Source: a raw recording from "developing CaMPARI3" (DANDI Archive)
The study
CaMPARI is a fluorescent calcium sensor that violet light converts permanently from green to red while calcium is high. Its fluorescence also dims reversibly on binding calcium, opposite in sign to GCaMP. To develop CaMPARI3, CaMPARI1 and candidate variants were expressed in mice with viral vectors and compared by two-photon imaging of living visual cortex.

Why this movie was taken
It is one of many recordings made to compare variants. Living mouse phpV14-3 (P60, sex unknown) carries CaMPARI1 variant 14, delivered by retro-orbital PHP.N-capsid virus. Visual cortex, 160 µm deep by the recording's name, 950 nm, during visual stimulation of unstored type and timing. The metadata mention photoconversion; no violet-light times are given. Left: fluorescence, fixed contrast; a calcium rise darkens it. Right: same area, fall below each pixel's 85th percentile in noise units (1 black, 15 white); dimming appears white. 150 frames, 0-59.6 s, 0.4 s apart, each averaging 12 raw frames (30 Hz), smoothed in time and space (more on the right). A 172x172 px crop of a 512x512 field, enlarged 2-fold; crop and excerpt were placed using the authors' traces, not at random. No motion or bleaching correction; noise mottle, movement, bleaching, stray light or vessel shadows can show. Scale not recorded; orientation uncertain.

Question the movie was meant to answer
Does this variant's fluorescence change during visual stimulation, and if so where and when?

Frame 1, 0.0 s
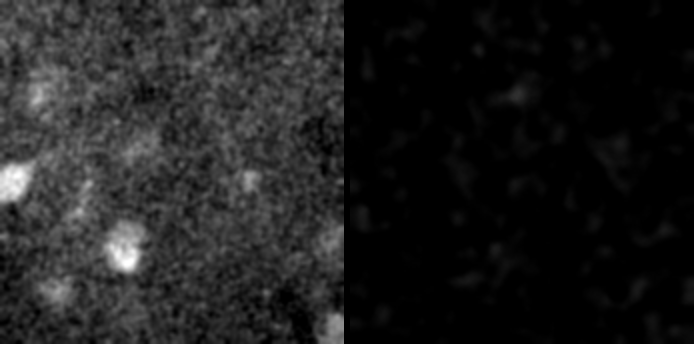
These cells lie in the upper cortex of a living mouse, probably layer 2/3 given the 160 µm depth, and most of the bright bodies are probably neuronal somata. They make a CaMPARI1 variant after a retro-orbital virus carried its gene into the brain. When a visual neuron fires, voltage-gated channels admit calcium. The sensor binds it and dims within seconds or less, then recovers as pumps and exchangers clear the calcium. Violet light given while calcium is high would also convert the sensor permanently, but no such pulse is documented here. The test is whether visual drive raises calcium enough for this variant to dim reversibly, and in which cells.

At the start, two somata stand out, one at the tissue edge and one lower in the field, among several fainter cells and a diffuse glow probably from neuropil and out-of-focus processes. Their brightness combines sensor amount, focus and calcium level, so a faint cell is not necessarily an active one. The dimming map is almost empty: neither bright soma sits clearly below its own upper baseline, and the strongest faint patch, in dim tissue above the middle cells, is within what noise could give. The population therefore appears near its low-calcium state, with no convincing response yet.

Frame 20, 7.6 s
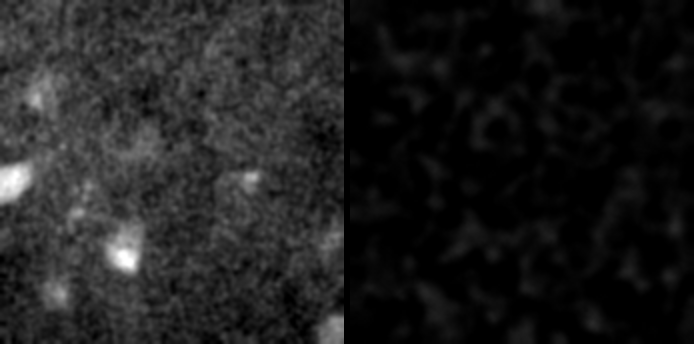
Between about 5 and 6.4 s the tissue shifts from its near-baseline state to a faint, widespread dimming that persists at 7.6 s. The dimming map, almost empty until then, fills with weak mottle across the spaces between cells, with no single soma leading. If this is calcium, the likely source is neuropil: many axons and dendrites admitting calcium together, as visual drive or a change in arousal can produce in cortex, with the sensor in their fine processes dimming. A small brain movement, a shift in blood volume or a slight drop in excitation could also lower the whole field at once, and without stimulus times these cannot be separated.

The bright edge soma stays steady. The lower bright soma keeps its strong lower part, and the weak map signal near its upper part is no stronger than patches elsewhere, so no cell-specific response is established.

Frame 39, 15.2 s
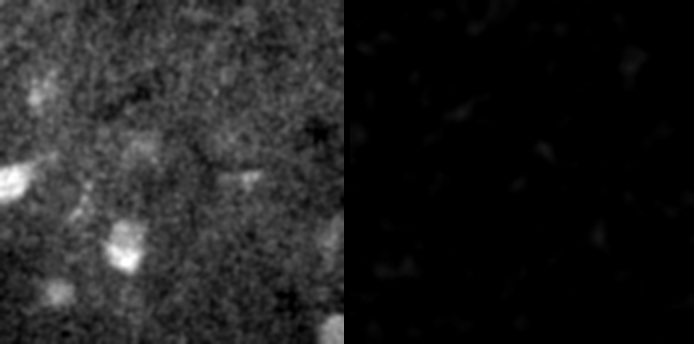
The tissue returns to its upper-baseline state: the weak, widespread dimming is fainter by 8.8 s, almost gone by 10 s, and only isolated specks remain through 15.2 s. If neuropil calcium caused it, pumps and exchangers have now cleared the ion and the sensor has brightened again, showing reversible binding without photoconversion. A passing movement or blood-volume change would reverse just as well.

The upper part of the lower soma dims most at about 8.0 to 8.4 s, beyond the mottle around it, then recovers by about 10 s while its bright lower part hardly changes. A calcium rise from firing should fill the whole cell body, so this one-sided dip is better read as a slight displacement or focus change, or as noise, than as a response.

The edge soma's process, probably a dendrite, becomes clearer from 12.8 s, a thin process appears beside the small cell across the field, and a dark streak, possibly a capillary, lengthens in the upper tissue. Neurites do not grow this fast, so the focal plane probably wanders slightly. These changes come after the dimming has ended, so they show that movement occurs without showing that it caused the dimming. A visual response remains undemonstrated.

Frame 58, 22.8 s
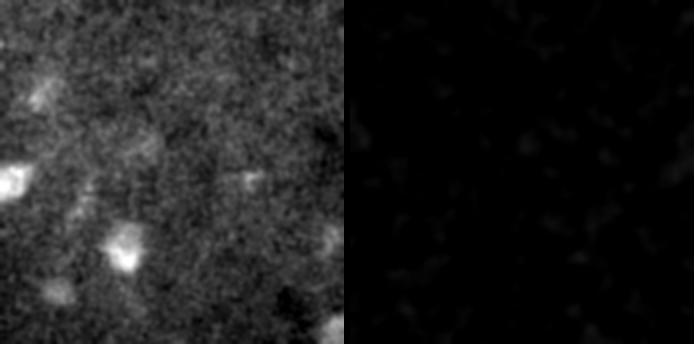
The tissue dims briefly as a whole for a second time: the weak mottle returns across the field by 16.4 s, thins by 17.6 s and is nearly gone by 19.2 s, with only sparse specks through 22.8 s. It begins about 10 s after the first episode and is again shared across the field, with no soma standing out. The neuropil dims within about a second and brightens over two to three seconds. Recurrence makes a one-off drift less likely. Calcium entering many axons and dendrites together, then being cleared, would fit that course, but so would repeated movement, blood-volume changes linked to arousal, or a drop in excitation. Two episodes without stimulus times cannot establish visual locking.

The edge soma's process fades, reappears near 20.4 s and fades again, and the dark streak seen at 15.2 s is gone, as expected if small focus changes come and go. The bright somata hold steady, so no cell-specific response has appeared.

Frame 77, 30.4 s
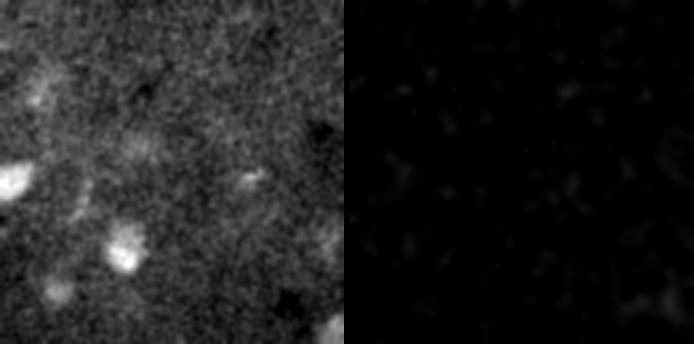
The tissue dims as a whole for a third time, more briefly and less deeply than before: weak mottle appears across the field at 23.2 s, is strongest near 23.6 s, is almost gone by 25.2 s and is nearly absent at 26.4 s. It starts about 8 s after the second episode, which itself followed the first by about 10 s, so the spacing is only loosely regular. Neuropil calcium rising and clearing within about two seconds would fit, but so would movement, blood-volume changes or a drop in excitation.

A fainter mottle returns at 29.2 s. By 30.4 s the strongest dimming lies in the tissue around a dark profile, possibly a vessel, near the corner soma. That profile and another at the tissue edge also look darker, which favours a small focus or vascular change over local firing, though noise could produce it. The neurite between the two bright somata sharpens from beads to a thin curve, also consistent with slight focus change. Both bright somata hold steady, so no cell-specific response is evident.

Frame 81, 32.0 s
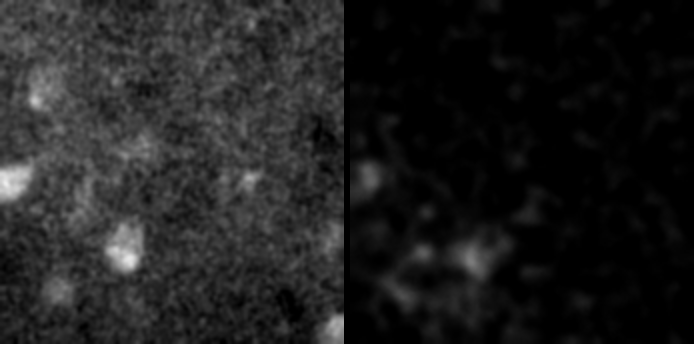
The first dimming tied to identifiable cells now appears: both bright somata fall below their upper baseline together, along with tissue around the small soma below them. The fall begins as a faint patchy arc in that tissue at 31.2 s, strengthens by 31.6 s, and by 32.0 s is strongest over the lower bright soma, with a second peak on the edge soma. Both somata also look dimmer in fluorescence, and the small soma fades, while the rest of the field stays near baseline. This fits calcium entering a local group of firing neurons and their neuropil, with the sensor dimming as it binds. Smoothing blurs the apparent tissue-first order.

A focus shift is still a serious rival: over the same second the neurite between the bright somata blurs, the upper cell near the tissue edge becomes clearer and the dark profiles change shape. Without stimulus times, this is a candidate response only; recovery with an unchanged focal plane would strengthen it.

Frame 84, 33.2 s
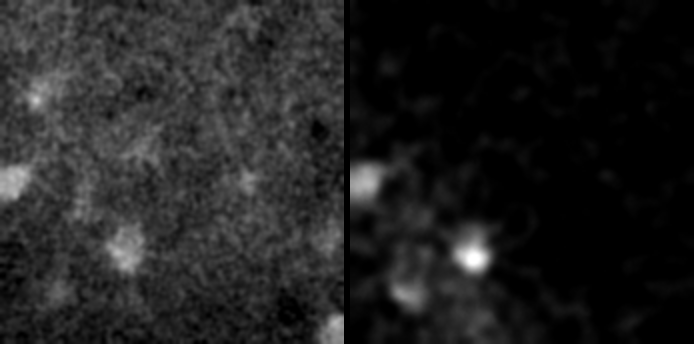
The dimming deepens in the cell bodies and in the neuropil around them, as expected if calcium keeps rising in a local group of firing neurons and their processes. The lower bright soma falls steadily from 32.0 s to near the top of the map's range at 33.2 s. Its bright lower part fades to the level of the rest of the cell while its outline stays in place. The edge soma dims in parallel and loses a similar amount of fluorescence, and the small soma fades almost into the neuropil. The tissue between these cells dims too, by more than in the earlier field-wide episodes, from calcium in local processes, out-of-focus light from the somata, or both. A ramp of about two seconds probably reflects continued spiking, slow sensor binding, or both, lengthened by smoothing.

The corner soma and upper cell show no comparable signal, and the neuropil on the far side of the field stays near baseline. That selectivity, with stable outlines, favours calcium over a whole-field focus or excitation change. Local tilt or displacement remains possible, since a dark profile also becomes more compact. No recovery has begun, so reversibility and visual locking remain untested.

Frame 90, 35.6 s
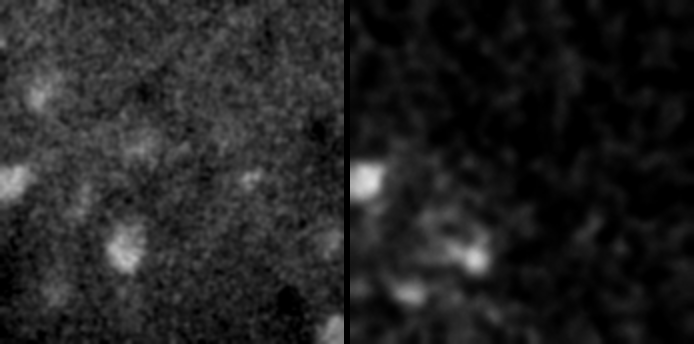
The cells in the local group now separate in time: the lower bright soma begins to recover while the edge soma stays dimmed. The lower soma holds near the top of the map's range until about 34.8 s, weakens at 35.2 s and drops clearly by 35.6 s, when its fluorescence brightens within the same outline. Pumps and exchangers are probably clearing its calcium, freeing the sensor to brighten again. The edge soma deepens until about 34.8 s and then plateaus, probably through longer firing or slower clearance. The small soma changes little, weakening slightly at the end.

Dimming also briefly extends from the edge soma along its process at 33.6 to 34.0 s, as calcium in a dendrite could produce. The staggered courses make one shared focus or excitation change less likely. Still, the small cell across the field sharpens, and weak mottle returns everywhere from 35.2 s, so movement may contribute. Recovery is only partial, and visual locking remains untested.

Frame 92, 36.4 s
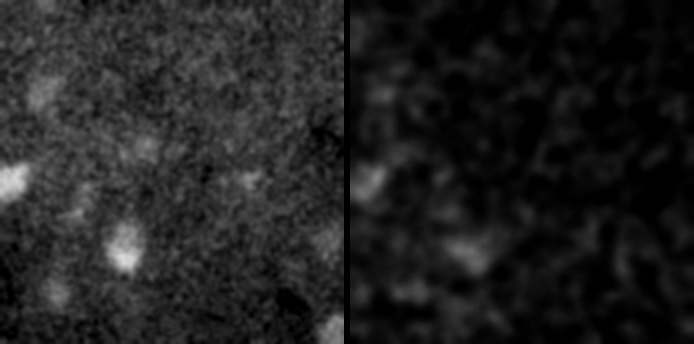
The local group now recovers together while the upper cell begins to dim. The edge soma leaves its plateau and brightens steeply, regaining about two fifths of its lost fluorescence between 35.6 and 36.4 s, and the lower and small somata continue back more slowly. The lower soma regains its bright lower part in the same place, and the small soma stands out from the neuropil again. Firing has probably fallen, so pumps and exchangers outpace calcium entry and the sensor releases its ion. This return supports reversible binding rather than photoconversion or bleaching.

The upper cell and the tissue around it, near baseline until about 35.2 s, fall as the others recover, so calcium may have reached that cell later. The neuropil on the far side of the field dims over the same seconds, so part of this late fall is shared, and movement could add to it.

The edge soma lagged the lower one by only about a second. A shared loss of drive, such as a stimulus ending, could explain the joint recovery, but so could a returning focal plane: the neurite and a dark profile change shape again. Recovery is still incomplete.

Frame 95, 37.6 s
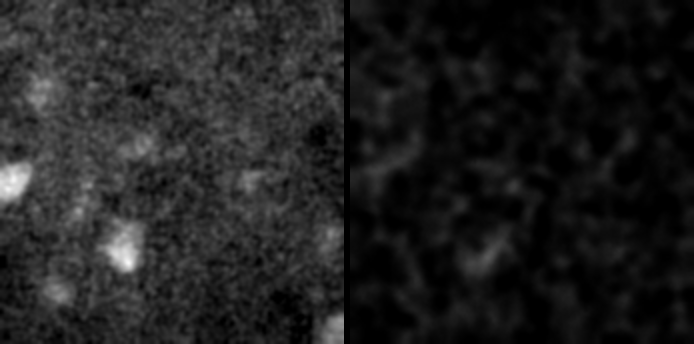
The local group continues toward its low-calcium state, with roughly two thirds of the lost fluorescence regained by 37.6 s, about six seconds after the dimming began. The edge soma loses most of its map signal by 37.2 s, the small soma sinks toward the background mottle, and the lower soma clears more slowly. Pumps and exchangers have probably removed much of the calcium, but the still-dimmed neuropil around these cells holds their signal above baseline.

The upper cell instead reaches its lowest fluorescence near 36.8 s, about two seconds after the local group, and has only begun to recover by 37.6 s. Its fall exceeds that of its surroundings, so it may carry a late, modest calcium rise of its own, although its dim and diffuse outline leaves movement possible.

In the lower and edge somata, what remains no longer fills the cell bodies: it narrows to a streak along one flank of the lower soma and a faint arc beside the edge soma, perhaps along its process. Lingering dendritic calcium is possible, but rim-like remnants also arise when a cell shifts slightly. The reversible calcium response is better supported, but movement is not excluded and visual locking remains untested.

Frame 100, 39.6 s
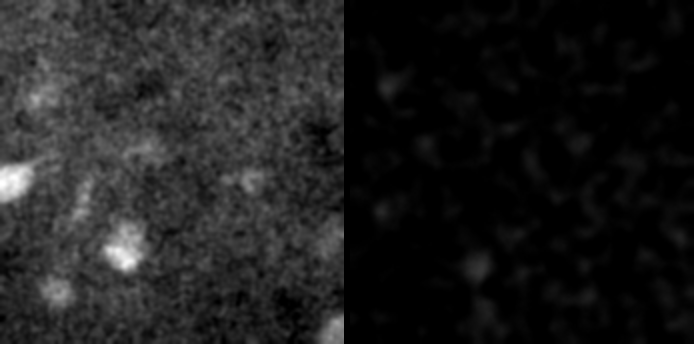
The local group and the surrounding neuropil settle close to their upper-baseline state, nearly completing the cycle that began near 31 s. The field-wide mottle present since 35.2 s thins from 38.4 s and is sparse by 39.2 s. It began after the local group had dimmed, so the two signals probably have at least partly separate causes. Calcium clearance would let the sensor brighten in both.

The edge and small somata are back at or near their earlier fluorescence by 39.6 s. The arc beside the edge soma fades by about 38.8 s while its process becomes visible along much the same path. This fits a dendrite losing calcium, but the process has come and gone before without a somatic response, so refocusing is as likely. The neurite between the bright somata also sharpens.

The lower soma has regained only about four fifths of its loss, with a remnant at its lower tip, and the upper cell, which dimmed later, less than half of its smaller one. Slow calcium clearance or sensor release could leave such tails. The lower soma's bright part has also changed shape slightly, so displacement or some loss of sensor may contribute. Reversibility is well supported, but visual locking is still untested.

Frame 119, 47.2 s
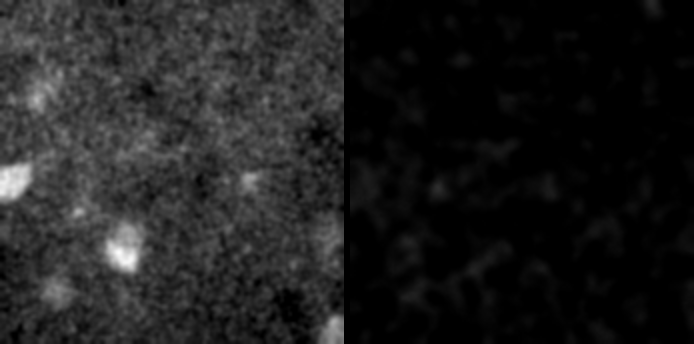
The edge soma dims modestly a second time near 46 s, after several seconds close to its low-calcium state. Its fluorescence falls from about 44 s, is lowest at 46.0 to 46.4 s at roughly a third of the first response's depth, and has half recovered by 47.2 s. The small soma and nearby tissue fall a little over the same seconds, while the lower bright soma and the wider neuropil hardly change. A short bout of firing in part of the local group would fit. The edge soma's process sharpens near 45.6 s as the soma dims, however, so a small shift in the focal plane is a real rival.

The lower soma's remnant from the first response is faint by 42.0 s, but its bright lower part stays slightly below its earlier level through 47.2 s. Incomplete calcium clearance, a small displacement or slight bleaching could each leave that deficit. Most of both bright somata's fluorescence had returned before 44 s, which still argues against bleaching or permanent conversion as the main cause of the first fall.

The neurite between the bright somata also comes and goes, reduced to a bead by 47.2 s. No field-wide episode comparable to the earlier ones is evident, which weakens any regular rhythm. Visual locking remains untested.

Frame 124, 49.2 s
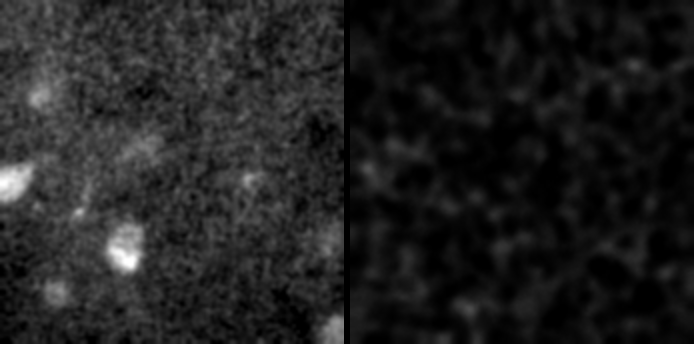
The tissue begins another shared dimming, about ten seconds after the last field-wide mottle cleared. The map stays nearly empty through 48.4 s, then signal appears across the neuropil at 48.8 s and strengthens by 49.2 s, already as deep as in the early episodes. Calcium entering many axons and dendrites together could do this, as could movement, a blood-volume change or a drop in excitation. The longer gap since the previous episode further weakens any regular rhythm.

The neurite between the bright somata lengthens from a bead to a thin line by 48.0 s, and the diffuse cell above it becomes clearer by 48.4 s, both before the mottle rises. A slight focus change therefore probably came first, which makes movement a plausible contributor. The upper and small cells also look more compact by 48.8 s.

The edge soma has not fully recovered from its modest dip near 46 s and now falls again slightly, with a faint patch at its upper part. The small soma also begins to dim, whereas the lower bright soma stays bright. Both changes are barely above their surroundings, so a new response of the local group is not yet established.

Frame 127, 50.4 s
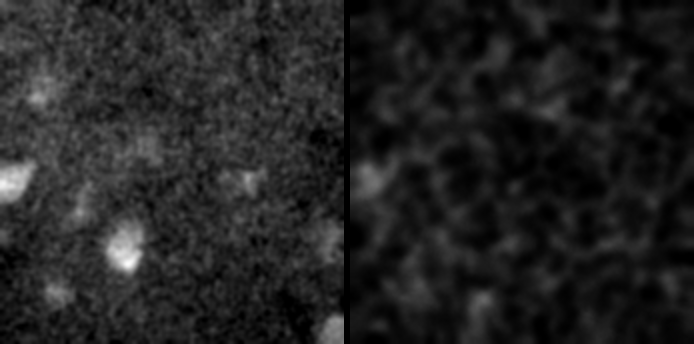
The edge soma now dims beyond the shared neuropil signal, possibly as calcium rises again in that cell. Its weak patch strengthens at each step from 49.2 s, spreads from the upper part over more of the soma by 50.0 s, and by 50.4 s an arm follows the base of its process. Calcium entering soma and dendrite during modest firing would do this. Its fluorescence loss since 48 s is about a third of that in the 31 to 37 s response. The small soma also dims somewhat more than the neuropil, though its patch is less distinct.

The neuropil mottle keeps thickening too, into the deepest field-wide dimming so far. A field-wide drop in excitation should dim both bright somata, yet the lower one shows little map signal, so that alone does not explain the edge soma. Movement could: the lower soma's internal pattern smooths, the neurite broadens and the small cell across the field changes shape. A patch in tissue below the lower soma also persists without a clear cell. This is a candidate response in one or two cells, not a repeat by the whole group.

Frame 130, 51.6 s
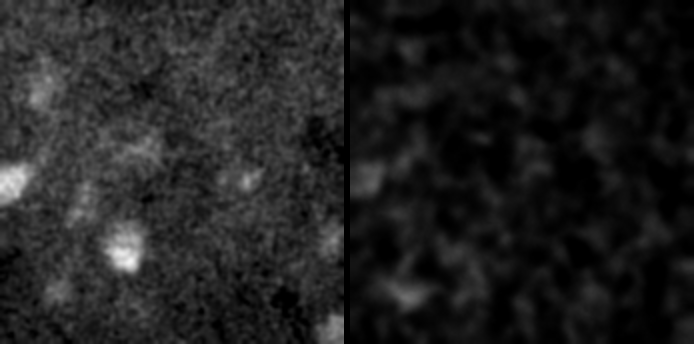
The shared neuropil dimming eases, but only partly, while dimming concentrates on two members of the earlier local group. The field-wide mottle thins from about 51.2 s and is sparser by 51.6 s, with roughly a third of the neuropil's loss regained. If calcium caused it, axons and dendrites are clearing the ion but have not finished.

The small soma continues a fall that began with the neuropil: the patch over it becomes distinct from 50.8 s and strengthens through 51.6 s, while its fluorescence fades toward the neuropil. By then it has lost more than half as much fluorescence as in the 31 to 37 s response. The edge soma stops deepening and weakens only slightly, and the arm along its process breaks up. Modest calcium entry in both cells would fit, although the edge soma's dip remains well below its first response and the lower bright soma shows only a small fall, little beyond the tissue around it.

Movement is a strong rival, because the diffuse middle cell broadens, the upper cell elongates and the lower soma's bright part changes shape over the same second. The patch below the lower soma weakens. At most, this is a partial response of the group.

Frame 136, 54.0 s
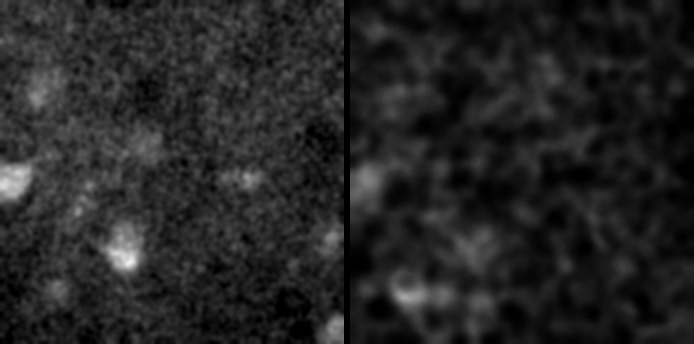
All three members of the local group now begin to dim together, on top of a new field-wide dimming. The edge soma had brightened only slightly by 53.2 s, so its earlier modest dip never cleared before it falls again from 53.6 s. The lower bright soma, nearly absent from the partial response so far, gains a weak patch at 53.6 s that spreads over the cell by 54.0 s, with a slight loss of fluorescence. The small soma also never recovered and leads. Its signal extends sideways into nearby tissue from 53.2 s and forms a partial ring by 54.0 s, probably sensor in cytoplasm around a nucleus or a slightly displaced cell edge.

The neuropil had stayed partly dimmed since about 49 s and by 54.0 s has fallen below its previous lowest level. The upper, corner and middle cells dim a little with it. The tissue patch below the lower soma, which never cleared, strengthens again. The first response began around the small soma while the far neuropil stayed steady, whereas here the whole field falls at once. Shared neuropil activity, movement or an excitation drop could therefore contribute more than before, and all three somatic map signals remain below their first-response peaks.

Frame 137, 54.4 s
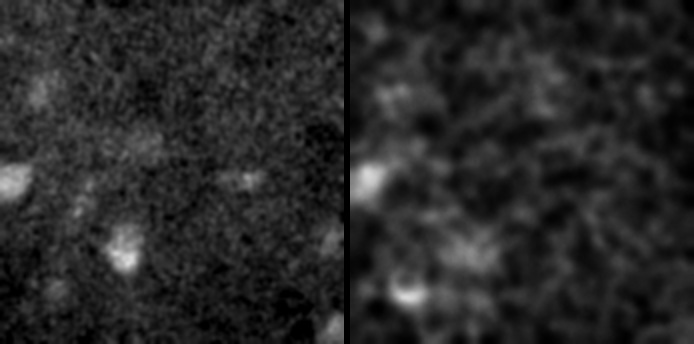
The local group's renewed dimming strengthens inside a field-wide dimming that is itself now the deepest of the recording so far. The edge soma rises fastest: its map signal climbs steeply within 0.4 s to fill the visible cell body, and its fluorescence falls within much the same outline, as expected if renewed firing is admitting calcium faster than pumps remove it. The lower bright soma also dims a little as its patch broadens and strengthens, but it trails the other two.

The neuropil, the upper cell, and the corner and middle cells outside the group all fall over the same step. The edge and small somata gain more than these, which favours calcium in them, but the lower soma's fall is no larger in proportion than the corner or middle cell's. A shared cause, whether population calcium, movement or an excitation drop, could therefore account for much of the lower soma's signal.

The small soma intensifies mainly along its lower flank, while its centre stays dark. Such a one-sided crescent fits a slight cell shift at least as well as the cytoplasmic ring I suggested, so movement may contribute there. Recurrence in the edge and small cells supports a calcium response, but visual locking remains untested.

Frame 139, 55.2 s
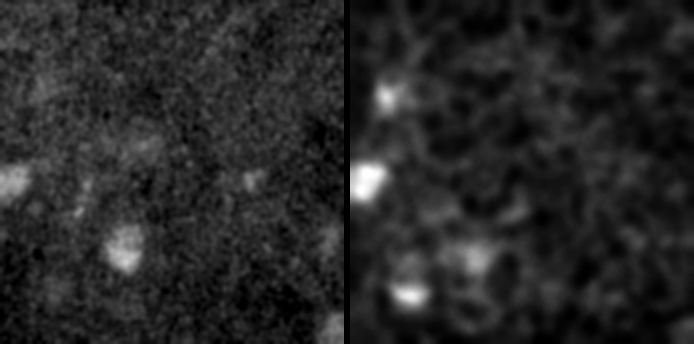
The edge soma's second strong dimming nears its peak as the field-wide dimming reaches its own, and the upper cell now dims strongly with them. The edge soma's map signal nears the top of the range by 54.8 s and holds there at 55.2 s, while its fluorescence falls within a similar outline to about its level in the first response. The upper cell, which dimmed only late and modestly after the first response, now falls further and at the same time as the edge soma, sinking into the neuropil. Voltage-gated calcium entry during renewed firing would explain both. The small soma again fades almost as deeply as in the first response, with its signal on the lower flank. The lower bright soma loses only about two thirds as much as before, so the cells' relative strengths differ.

The neuropil is lowest at about 54.8 s and has barely begun to recover at 55.2 s. The corner and middle cells, outside the local group, are also at their dimmest near 54.8 s. Unlike the first response, this one is therefore local excess on top of a fall shared by the whole field, so population-wide calcium, movement or a drop in excitation may all contribute. Recovery and visual locking are still untested.

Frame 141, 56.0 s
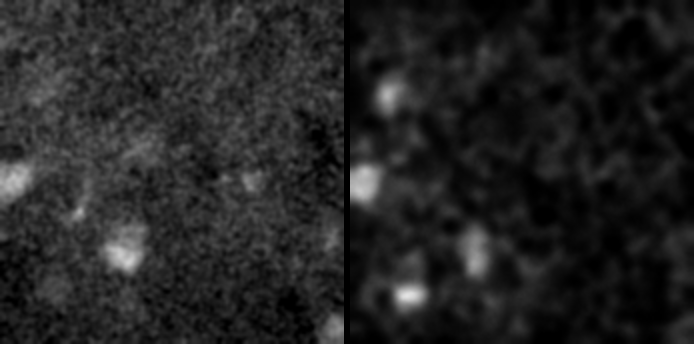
The edge soma passes its peak and begins to recover, as expected once firing slackens and pumps and exchangers outpace calcium entry. Its map signal eases at 55.6 s, then falls more clearly by 56.0 s, while its fluorescence brightens at the tissue edge. The upper cell weakens in parallel, though it stays well above its surroundings. The small soma loses a little signal.

The lower bright soma does not follow: its patch narrows to an upright band over the cell without clear loss, even though its bright lower part sharpens. In the first response this cell recovered before the edge soma, so the order may now be reversed.

The neuropil continues to brighten but is still about as dim as in the deepest earlier field-wide episode. The cells stand out more clearly because the shared signal is receding faster than theirs, which points to some local calcium rather than a field-wide change alone. The lower soma in particular holds its signal while the corner and middle cells recover. The neurite changes from beads to a thin curve, so refocusing could contribute. Recovery is only starting, and visual locking remains untested.

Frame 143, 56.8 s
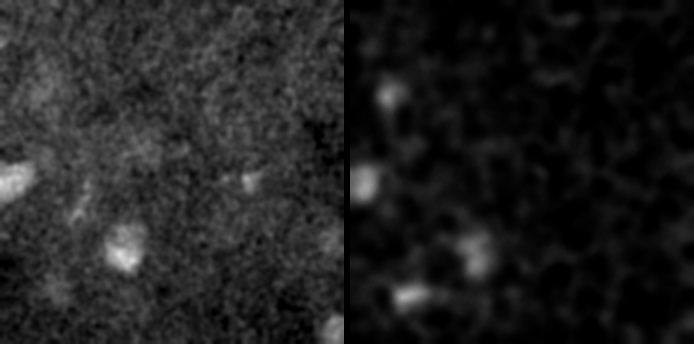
The local group and the upper cell now recover together, probably because firing has slackened and calcium is being cleared, letting the sensor brighten. The edge soma, upper cell and small soma lose map signal at each step from 56.0 to 56.8 s, while the edge soma's fluorescence rises most and the small soma and upper cell become clearer against the neuropil. What remains on the small soma still lies along the lower flank, so a slight displacement may be mixed in.

The lower bright soma weakens least, and its band broadens near the top. It therefore trails the others, which supports the reversed order of recovery; a single shared focus or excitation change would not readily produce that. A faint tail below the upper cell appears from 56.4 s and could be a calcium-loaded dendrite, but it is close to the mottle.

The neuropil has regained roughly 60% of its loss but remains below its upper baseline, so part of the cells' remaining dimming is still shared. The local cells nevertheless stay dimmer, in proportion, than the corner and middle cells outside the group. The neurite and the small cell across the field also change shape, so movement is not excluded, and recovery is incomplete.

